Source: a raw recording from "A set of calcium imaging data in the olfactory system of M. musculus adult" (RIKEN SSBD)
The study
Two-photon GCaMP imaging in living adult mice of olfactory sensory neurons and of mitral/tufted cell dendrites in olfactory bulb glomeruli, under controlled nasal airflow and odor presentation. Series vary airflow rate, odor, dilution, and periodic versus continuous airflow.

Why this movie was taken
It is one trial of many, not chosen for what it shows; the file name suggests a supplementary figure (S4A-S4B). A tracheotomized mouse, olfactory bulb, GCaMP3 in mitral/tufted cells (dendrites in glomeruli, inferred). Odor: acetophenone, 1:100 (dilution inferred). Artificial sniffing, one cycle per 0.6 s (inferred). Stimulus times are not recorded; onset near 55 s is inferred from other sampled trials of the series. Both panels show the same 509 x 509 µm field. Left: fluorescence. Right: dF/F against the mean of 48-53 s (black no change; red, yellow, white increasing; blue, cyan decreasing; white is +150% or more, so stronger changes clip). 88 frames, 0.429 s apart, 3-frame running mean, 39.9 to 77.3 s of an 81 s recording. No motion or bleaching correction; sniffs are not resolved, and flicker or banding may be aliasing.

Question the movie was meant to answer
Does fluorescence in this field change around odor presentation and, if so, where, when and in which direction?

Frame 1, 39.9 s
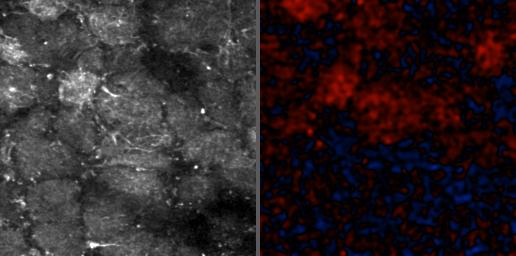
The field is the glomerular layer of the olfactory bulb, where each rounded, paler territory, roughly 70-130 µm across, is a glomerulus packed with mitral/tufted cell dendrites carrying GCaMP3. From other work, axons of sensory neurons expressing one odorant receptor converge on one or two glomeruli per bulb and release glutamate onto these tufts, while local interneurons shape and inhibit the response. Calcium entering the dendrites during depolarization and spiking brightens GCaMP3. The bright fibres along glomerular borders are probably dendrites, and the darkest gaps probably blood vessels.

Tracheotomy separates breathing from nasal airflow, so artificial sniffs set when odor reaches the epithelium. The trial asks which glomeruli acetophenone excites or suppresses, and when.

At 39.9 s, before the inferred onset, the network is at rest but not silent. A few glomeruli, including the brightest compact one, its large neighbour and one at the anterior or posterior edge (orientation is not given), sit modestly above their own 48-53 s level, with patches following glomerular outlines. That suggests ongoing spontaneous or airflow-driven dendritic activity that is slightly lower later, although slow drift could contribute. The weak, band-like decreases elsewhere may be sampling of the sniff cycle by the scan, so I would not call them inhibition.

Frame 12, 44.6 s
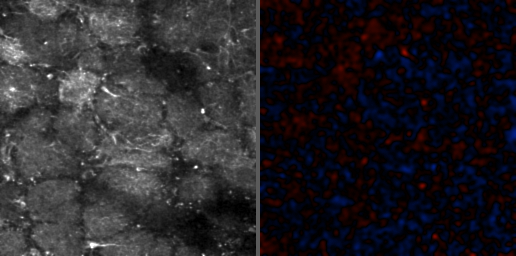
The glomeruli that were mildly active at 39.9 s settle to their pre-odor level, each on its own schedule. The edge glomerulus has largely dropped back by 40.8 s, and the large central one weakens then and loses its excess by 41.6 s. The compact bright glomerulus stays elevated, with some fluctuation, through about 42.9 s and fades to near baseline by 44.6 s.

This staggered, glomerulus-by-glomerulus decline makes bleaching or slow drift, which I allowed for earlier, a poor main explanation. More likely, a bout of spontaneous or airflow-driven input ended, and calcium was cleared from the mitral/tufted tufts. Cells sharing a glomerulus receive common sensory input and are coupled in their tufts (known from other work), so each territory would tend to fall as a unit. Indicator decay and frame averaging blur the exact timing.

The remaining weak, scattered decreases do not establish inhibition. The network is now close to its reference state, before the inferred odor onset.

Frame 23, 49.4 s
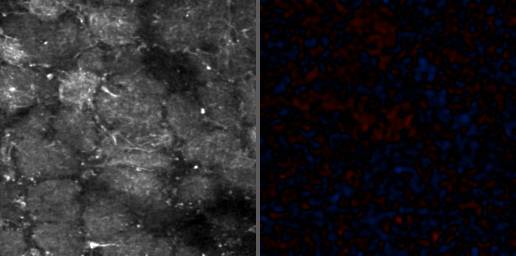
The glomerular network stays at rest, with no sustained excitation or suppression before the inferred odor onset. The mitral/tufted tufts show only faint, shifting fluctuations of 3-5%. A glomerulus beside the bright elongated cell near the lower edge rises at 45.1-45.5 s, part of the large central glomerulus is weakly raised from about 46 to 48 s, the band just below it joins briefly at 48.1 s, and a territory beyond that flickers at 48.5 s. By 49.4 s, only a faint excess remains in another part of the central glomerulus.

Some of this may be spontaneous or airflow-driven dendritic calcium; in other work, nasal airflow feeds the basal activity of glomeruli [PMC13116878]. However, a weak recurrence at about 1.5 s is what a 0.6 s sniff cycle would leave when sampled every 0.43 s, so I would not call any of these a response. The decline I described earlier lasted several seconds in the compact glomerulus, longer than one such cycle, so sampling does not readily explain it.

The last frames fall within the 48-53 s reference period, so their near-zero change is partly built in.

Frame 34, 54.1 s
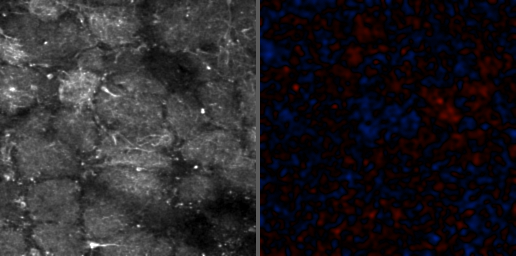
The mitral/tufted network remains near rest, with no clear odor response by 54.1 s. Through 52.4 s the tufts show only weak, shifting rises and dips, none holding in one glomerulus.

The closest thing to an event comes last. At 53.2 s, dendrites in the elongated glomerulus beside the large central one rise slightly, as do those in the next glomerulus beyond it. The first is still raised at 54.1 s, whereas the second has largely faded and the central glomerulus has dipped slightly. The rises probably reflect brief spontaneous or airflow-driven input to individual glomeruli. An early odor effect is possible because the onset time is only inferred, but the second rise fades rather than building.

Interneuron inhibition could lower the central tuft, but this dip is comparable to earlier fluctuations and may come from sampling different sniff phases. The running mean also makes neighbouring moments partly share data, so this brief persistence is weak evidence.

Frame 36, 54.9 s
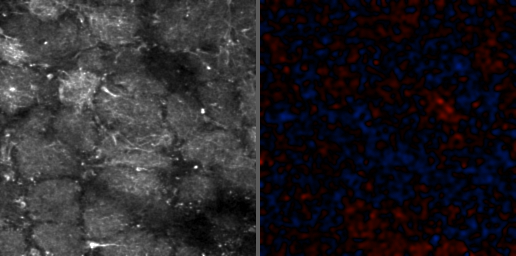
The dendrites of the elongated glomerulus beside the large central one keep a small calcium excess, now the only steady feature in an otherwise resting network. The rise stays in the same part of that territory through 54.9 s without clearly growing or spreading. It has outlasted the three-frame averaging, since the 53.2 and 54.9 s averages share no raw frames, so I now give its persistence more weight than in my last note. It probably reflects modest sustained input to these mitral/tufted tufts, spontaneous or airflow-driven. Early odor drive is possible, but a rise that began near 53 s and has not built up does not establish it.

The central glomerulus stays slightly low at 54.5 s, then largely recovers by 54.9 s as weak decreases appear in the territories below it and faint increases toward the lower edge. This shifting, broad pattern fits sniff-phase sampling better than inhibition of particular glomeruli.

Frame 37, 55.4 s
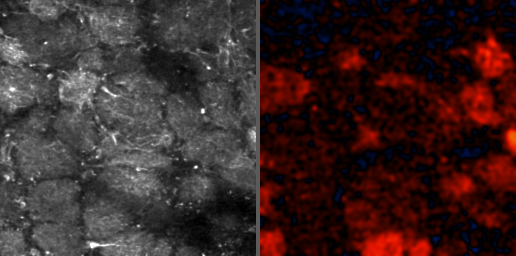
Many glomeruli are now excited almost together: mitral/tufted tufts gain calcium within one frame step, close to the inferred odor onset. Unlike the earlier flicker, the rise follows whole glomerular outlines. It is strongest in a small bright structure cut off by the field edge (about +40%), and clear at 12-24% in the two glomeruli on the far side of the elongated one, the large one around the bright cell body, and several along the lower edge. The compact bright glomerulus and most of the central one rise by no more than about 4%, so a uniform brightness shift cannot explain it.

Acetophenone probably activates several receptor types at this concentration, whose axons drive these tufts with glutamate; a change in airflow alone is not excluded. The three-frame mean dilutes the rise and blurs its start.

The elongated glomerulus gains only a little, from about 4 to 9%, so it may be weakly driven too; its small excess since 53 s came before any other glomerulus responded and was probably not odor drive. The faint lower-edge rise at 54.9 s, which I put down to sniff sampling, may have been the first trace of this response.

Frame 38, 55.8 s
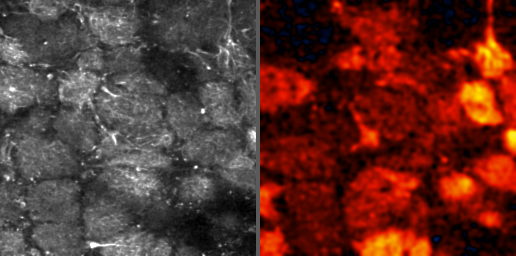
The mitral/tufted tufts are now strongly and selectively excited, and more glomeruli have joined. The two glomeruli beyond the elongated one (above +50%) and the lower-edge group gain much more calcium, while a glomerulus at the top and a large one below the central glomerulus have become clearly active. A thin process running into one strongly driven glomerulus also brightens, as does a star-shaped structure with its fibre at the central glomerulus's border. These are probably dendrites or tufted cells carrying spike-driven calcium entry.

The unequal gains fit receptor types with different sensitivities to acetophenone, shaped by local interneurons. The large glomerulus around the bright cell body started early but gains only modestly now, from about 12 to 22%, so its input may be levelling off. The compact bright glomerulus and some territories along the top stay near baseline, and no clear inhibition appears.

The running mean accounts for part of this build-up, so it does not prove gradual recruitment. The elongated and central glomeruli now reach about 19 and 14%, which makes odor drive likely there too.

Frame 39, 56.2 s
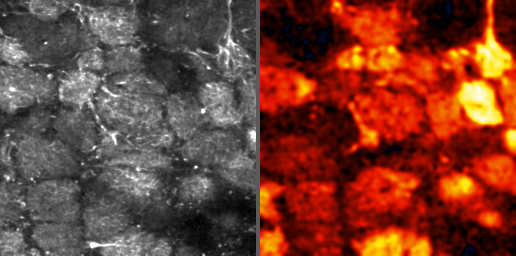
The odor-evoked excitation now spreads into glomeruli that lagged, while early responders gain in smaller steps. Mitral/tufted tufts of the central and elongated glomeruli gain calcium across their whole outlines, reaching about 31 and 40%; this makes odor drive likely in both, though it does not explain the elongated one's earlier excess. Two small glomeruli above the central one roughly double their excess to about 55%, the strongest glomerulus beyond the elongated one also doubles, to just above 100%, and a squarish glomerulus near the lower edge fills in.

The lower-edge group and the small structure at the field edge still rise, the latter to near 90%, but the glomerulus just below that structure gains only about 5 points, as though its input were already levelling off. Weaker or later receptor input, local excitation among tufts, or inhibition capping the early responders could produce this order. However, the largest gains lie in the upper field, so line-by-line sampling of the sniff cycle could contribute, although the running mean would damp it.

The compact bright glomerulus is clearly recruited at about 20%, late rather than unresponsive. Two top territories stay near baseline, so the response remains selective, with no convincing inhibition.

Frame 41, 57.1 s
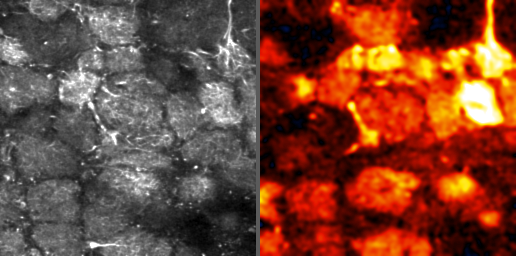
The glomerular response now splits by time course: some mitral/tufted tufts are already losing calcium while others are still gaining it. The large glomerulus around the bright cell body loses about half of its excess by 57.1 s, yet the end facing the compact bright glomerulus stays strongly excited near 70%, so that end is probably a separate small glomerulus. The small structure at the field edge and the glomerulus below it lose about two-thirds of theirs, and the lower-edge group also declines.

Meanwhile the compact bright glomerulus climbs to about 39%, trailing the strongest one by roughly a frame, so it is a late responder. A beaded fibre leaving its border and the star-shaped structure where that fibre ends rise with it, so they may belong to a cell serving this glomerulus. The two small glomeruli above the central one keep rising, and the strongest glomerulus passes the display limit in places.

Opposite changes in neighbours at the same scan height argue against line-by-line sniff sampling as the whole explanation, though it may contribute to the lower-edge loss. Early decline could reflect receptor adaptation, presynaptic inhibition or interneuron inhibition of the tufts; none falls clearly below baseline.

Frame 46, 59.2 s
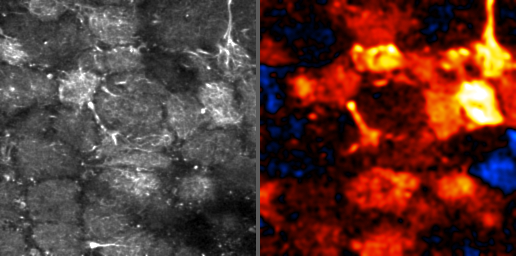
The odor response narrows, and the first convincing suppression appears, in tufts that had been excited seconds before. The territory at the field edge just below the most strongly excited glomerulus, which reached about +40% at 56.2 s, crosses its pre-odor level at 58.0 s and falls to about -16% by 59.2 s. The small structure at the edge above it reverses in the same way, from near 90% to about -20%. This is a biphasic response, unlike the earlier flicker.

Its cause is not visible here. Interneurons recruited by active glomeruli could inhibit these tufts, but the glutamate input itself may have dropped: in other work, suppressive mitral/tufted calcium responses nearly always came with less glutamate on the tufts [PMC8059884]. Either way, the loss below reference implies that these tufts had some resting activity to lose. Sideways tissue movement is too small to explain it.

The large glomerulus around the bright cell body is back at baseline, while its excited end persists.

The central glomerulus loses most of its calcium by 58.4 s and the squarish one fades more gradually, consistent with weaker or adapting input. The strongest glomerulus, one small glomerulus above the central one, and the star-shaped structure with its fibre stay active with moderate or slight loss, so excitation is sustained only in some circuits.

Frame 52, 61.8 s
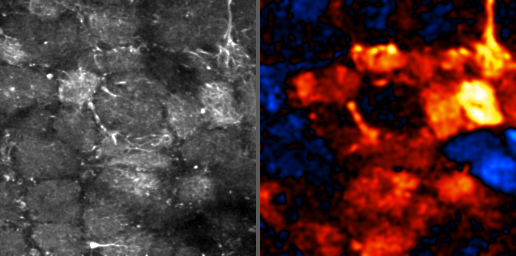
Suppression now appears in a second territory while the strongest excitation persists. Mitral/tufted tufts in the glomerulus adjoining the first suppressed one, weakly excited to about 18% near 56.6 s, dip faintly at 60.1 s, fall below their pre-odor level across much of the territory by 60.5-61.0 s, and reach about -10% by 61.8 s. The first territory deepens beyond -20%. The border with the still-excited elongated and strongest glomeruli is sharp, and the tissue stays in register, so movement or blood absorption is an unlikely cause.

The delay suggests a process that builds or outlasts weak excitation. Inhibition by interneurons from the active glomeruli would fit, but so would a fall in glutamate drive to these tufts through adaptation or presynaptic inhibition, and recordings of both signals elsewhere favour reduced glutamate [PMC8059884]. Calcium in the tufts alone cannot separate them.

The glomerulus at the top of the field fades to about baseline, and the small one above the central one slowly loses calcium, consistent with adapting input. Weak decreases also persist in territories on the side opposite the strongest glomerulus, but they are patchy, so slow drift could explain them.

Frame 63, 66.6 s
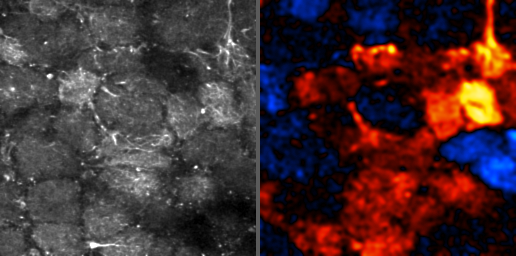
The odor response has settled into a slow, glomerulus-specific decline, with no abrupt collapse to mark odor offset. Mitral/tufted tufts in the strongest glomerulus lose a little calcium but stay highly active, near 90%, and the elongated one weakens only slightly. The star-shaped structure and its fibre, and the small glomeruli above the central one, fade further. This fits continuing but adapting sensory input, perhaps with growing presynaptic inhibition.

The central glomerulus, excited at 56.2 s, is essentially back at rest. Its interior looks slightly low from 63.5 s, but by only 1-3%, no more than territories that barely responded, so I would not call it inhibited. A small glomerulus cut by the opposite edge behaves differently: after a rise of no more than 10%, its decrease grows from about -5 to -14% within its outline. That is a further suppression candidate, too localized for a shared drift.

The two strongly suppressed territories hold steady beside active glomeruli, at about -24 and -15%, suggesting that the suppression is sustained rather than a brief rebound.

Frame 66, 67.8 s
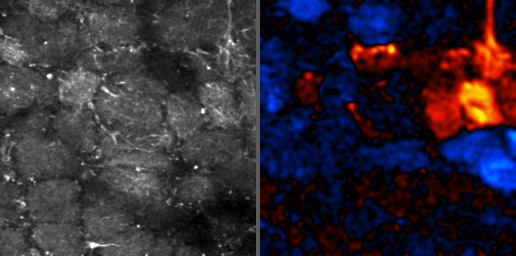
Much of the excited network now loses its drive within about a second, the first abrupt, shared decline and probably the start of odor offset, which was still missing at 66.6 s. Mitral/tufted tufts across the lower field weaken slightly at 67.0 s, lose about half their calcium by 67.4 s and are near their pre-odor level by 67.8 s. The territory just below the central glomerulus goes from weakly excited to about -8%, and the compact bright glomerulus and the star-shaped structure with its fibre lose most or all of their excess. Sensory axons probably release less glutamate as odor leaves the epithelium, while lingering inhibition or reduced resting input could produce the undershoot. A change in airflow is not excluded.

The strongest and elongated glomeruli lose a third to almost half of their excess but remain active, so their input or calcium outlasts the others'. The small glomerulus above the central one also declines, whereas the bright fibres along its border hold up better. The two strongly suppressed territories stay low, and the central glomerulus, already near baseline, hardly changes. Bleaching or uniform dimming would not produce such a selective, sudden fall.

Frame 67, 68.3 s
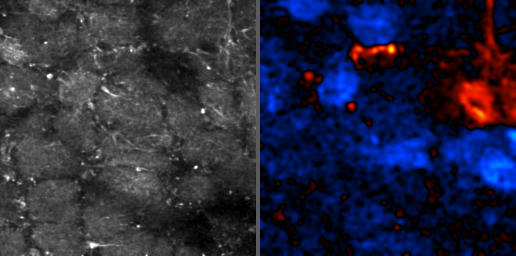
The odor-offset decline now reaches the glomeruli that had held on, so their drive ended only slightly later than the others', or their larger calcium load took longer to clear. Mitral/tufted tufts in the elongated glomerulus lose almost all their excess in one frame step. The strongest glomerulus and the tuft above it, with its incoming process, lose much of theirs but stay active. This suggests that glutamate release from sensory axons is ending, while calcium clearance and GCaMP3 decay, blurred by the running mean, set the visible tail.

The compact bright glomerulus falls from near baseline to about -16%, the star-shaped structure joined to it by the beaded fibre drops to a similar level, and the undershoot just below the central glomerulus deepens to about -18%. These tufts probably had resting, partly airflow-driven activity to lose, through lingering inhibition or reduced input. The central glomerulus also drops, from about -3 to -8% in one step; that is too abrupt for drift, though sniff sampling could contribute.

The bright band above the central glomerulus declines only a little. It resolves into a few fine processes that came up with the odor and remain in place against fixed landmarks, so sideways tissue shift does not explain it; calcium probably lingers in individual dendrites.

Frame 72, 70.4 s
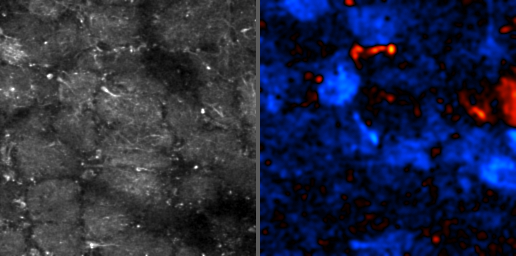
The odor-driven drive has largely ended, and the network now settles into a quiet state with lingering undershoot. Mitral/tufted tufts in the strongest glomerulus lose most of their remaining calcium by 69.1 s, leaving the bulk near baseline but one fibre about 27% above it. Its neighbour's incoming process, in the tuft above, returns to baseline by 68.7 s and later dips slightly below. A fast fall followed by a plateau fits clearance and GCaMP3 decay after glutamate release stops, with calcium lingering in a few dendrites. Sideways shift is too small to create such fibres; a slight focus change is less easily excluded.

The tuft at the field edge instead gains calcium, from about 18 to 27%, so probably not all input ended together.

The deepest undershoots are in glomeruli that showed little or no undershoot during the odor as well as in a suppressed one: the compact bright glomerulus and the small one at the opposite edge reach about -23%, and the one at the top about -18%. The star-shaped structure and its fibre sink further below the pre-odor level, with a lower-edge strip near a bright cell, and the earlier suppressed territories stay low. Lingering inhibition or reduced resting input could explain this. An abrupt start together with odor offset makes bleaching a poor explanation.

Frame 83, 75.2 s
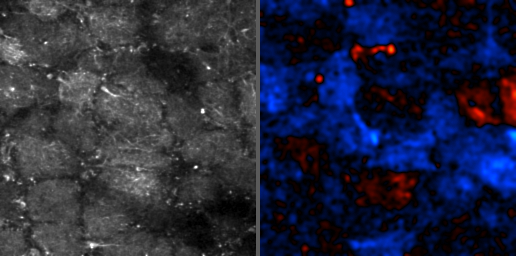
Spontaneous or airflow-driven activity is probably returning after the odor, while part of the undershoot fades. Mitral/tufted tufts of the glomerulus just below the undershooting band gain calcium: patchy from 71.3 s, the rise fills much of the outline by 73.4 s and holds through 75.2 s, beyond the averaging window. A glomerulus to its side, above the squarish one, joins faintly at 74.3 s and clearly by 75.2 s. Release from odor-recruited inhibition could contribute, but both rises are weak, a few percent.

The strongest glomerulus changes from a fibre-shaped excess to a weak rise across most of its outline by 73.4-74.3 s, its bulk going from about 1 to 7% while the fibre slowly fades. That suggests renewed input rather than only residual calcium.

The compact bright glomerulus partly recovers, from about -22 to -14%, and the small one at the top edge comes back to within about 8% of baseline by 75.2 s, so their undershoot was largely transient. The elongated glomerulus instead sinks slowly, from about -6 to -12%, and the star-shaped structure with its fibre and the two suppressed territories remain low. Recovery is therefore circuit-specific; lasting inhibition or reduced resting input is possible, and a slight local focus change could contribute.

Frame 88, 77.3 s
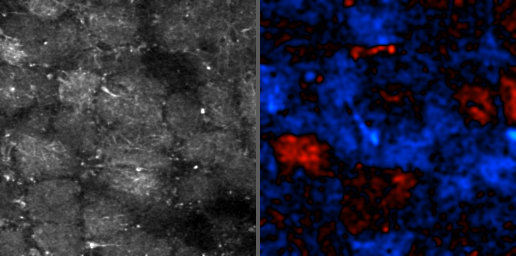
Spontaneous or airflow-driven activity now moves between glomeruli, well after the odor drive ended. Mitral/tufted tufts above the squarish glomerulus gain calcium across almost the whole outline by 76.0 s and are brightest at 77.3 s, about 13% above reference, when individual dendrites stand out in the fluorescence. The glomerulus below the undershooting band peaks near 76.0-76.4 s, then loses much of its excess. Because one rises while the other falls, a shared brightness drift cannot explain both. Shared sensory input, with tuft coupling, probably makes each territory act as a unit. A late odor rebound is possible, but bouts like those near 40 s suggest ordinary resting activity.

The strongest glomerulus and its field-edge neighbour keep a weak, fluctuating excess. The two suppressed territories recover in part, the deeper one from about -26 to -17%, consistent with fading suppression. The star-shaped structure and its fibre do not recover, although the compact glomerulus they connect to has regained about half of its loss. Surrounding cells keep their positions, so sideways shift is unlikely to explain this; one thin process slipping out of focus, or a lasting fall in its calcium, remains possible.

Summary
Olfactory sensory axons expressing the same receptor converge on glomeruli and excite mitral/tufted dendrites, while interneurons shape the output (known from other work). Here GCaMP3 reports calcium in those tufts. Before odor, individual glomeruli showed weak spontaneous or airflow-driven activity (39.9-54.9 s). From 55.4 s, many glomeruli gained calcium almost together, to different degrees, and most of the field was recruited by 57.1 s. Responses then diverged: the glomerulus around the bright cell body fell back within about two seconds, whereas the strongest one stayed high for over ten. Two territories bordering the strongest and elongated glomeruli were biphasic: excited first to about 40 and 18%, they fell below their pre-odor level from 58.0 s and about 60.5 s. Interneuron inhibition or a loss of glutamate drive could do this. A shared decline from 67.0 to 68.7 s probably marks odor offset, as glutamate release from sensory axons ended. Undershoot of up to about 25% followed in several territories, some of it transient, while a few single processes stayed bright. By 71-77 s, weak activity was moving between glomeruli again, and the two suppressed territories had only partly recovered.

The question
Yes. Fluorescence changes in both directions, close to the inferred odor onset. Increases begin at 55.4 s, follow whole glomerular outlines and cover about 70% of the field at 57.1 s; the strongest glomerulus passes the display limit. Decreases begin at 58.0 s in one edge territory and near 60.5 s in its neighbour, after brief excitation of both, and are plain at 67.8 s, when the strongest and elongated glomeruli remain excited. Most excitation ends by 68.7 s, when the compact and top glomeruli undershoot. The movie answers where, when and in which direction clearly, but only partly ties the change to odor: stimulus times are unrecorded, this is one trial, and an airflow change is not excluded. Sideways movement is too small to matter; slow drift or a slight focus change could affect weak late decreases and single fibres, and the running mean blurs onset order.

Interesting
1. In two neighbouring territories excitation turns into suppression about 2.5-5 s after odor onset, and the suppression outlasts the excitation next door. Lateral inhibition by periglomerular or short-axon cells is one explanation. Another is reduced glutamate drive: elsewhere, mitral/tufted suppression nearly always came with a smaller glutamate signal [PMC8059884], and strong lateral inhibition was scarce [PMC6367436]. The suppression itself is fairly certain, the mechanism is not. Imaging glutamate on the tufts together with calcium, repeat trials and local GABA receptor blockade would test it.

2. Glomeruli differ in onset and duration: the compact bright one responds about a frame late, fades by 67.8 s and then undershoots to about -23%. It is also the brightest compact glomerulus at rest, so it may have had ongoing, airflow-driven activity to lose. Receptor affinity, adaptation or local inhibition could set these courses. I am confident of the differences in duration, less of onset order. A dilution series with faster, sniff-locked imaging of axons and tufts would help.

3. A branched tuft brightens and the thin process entering it follows within about a frame; both stay active until about 68 s, so this is probably an apical dendrite of one mitral/tufted cell. This could show one cell's output within a glomerulus. I am moderately sure. Sparse labelling, tracing the process to its soma and recording spikes would test it.

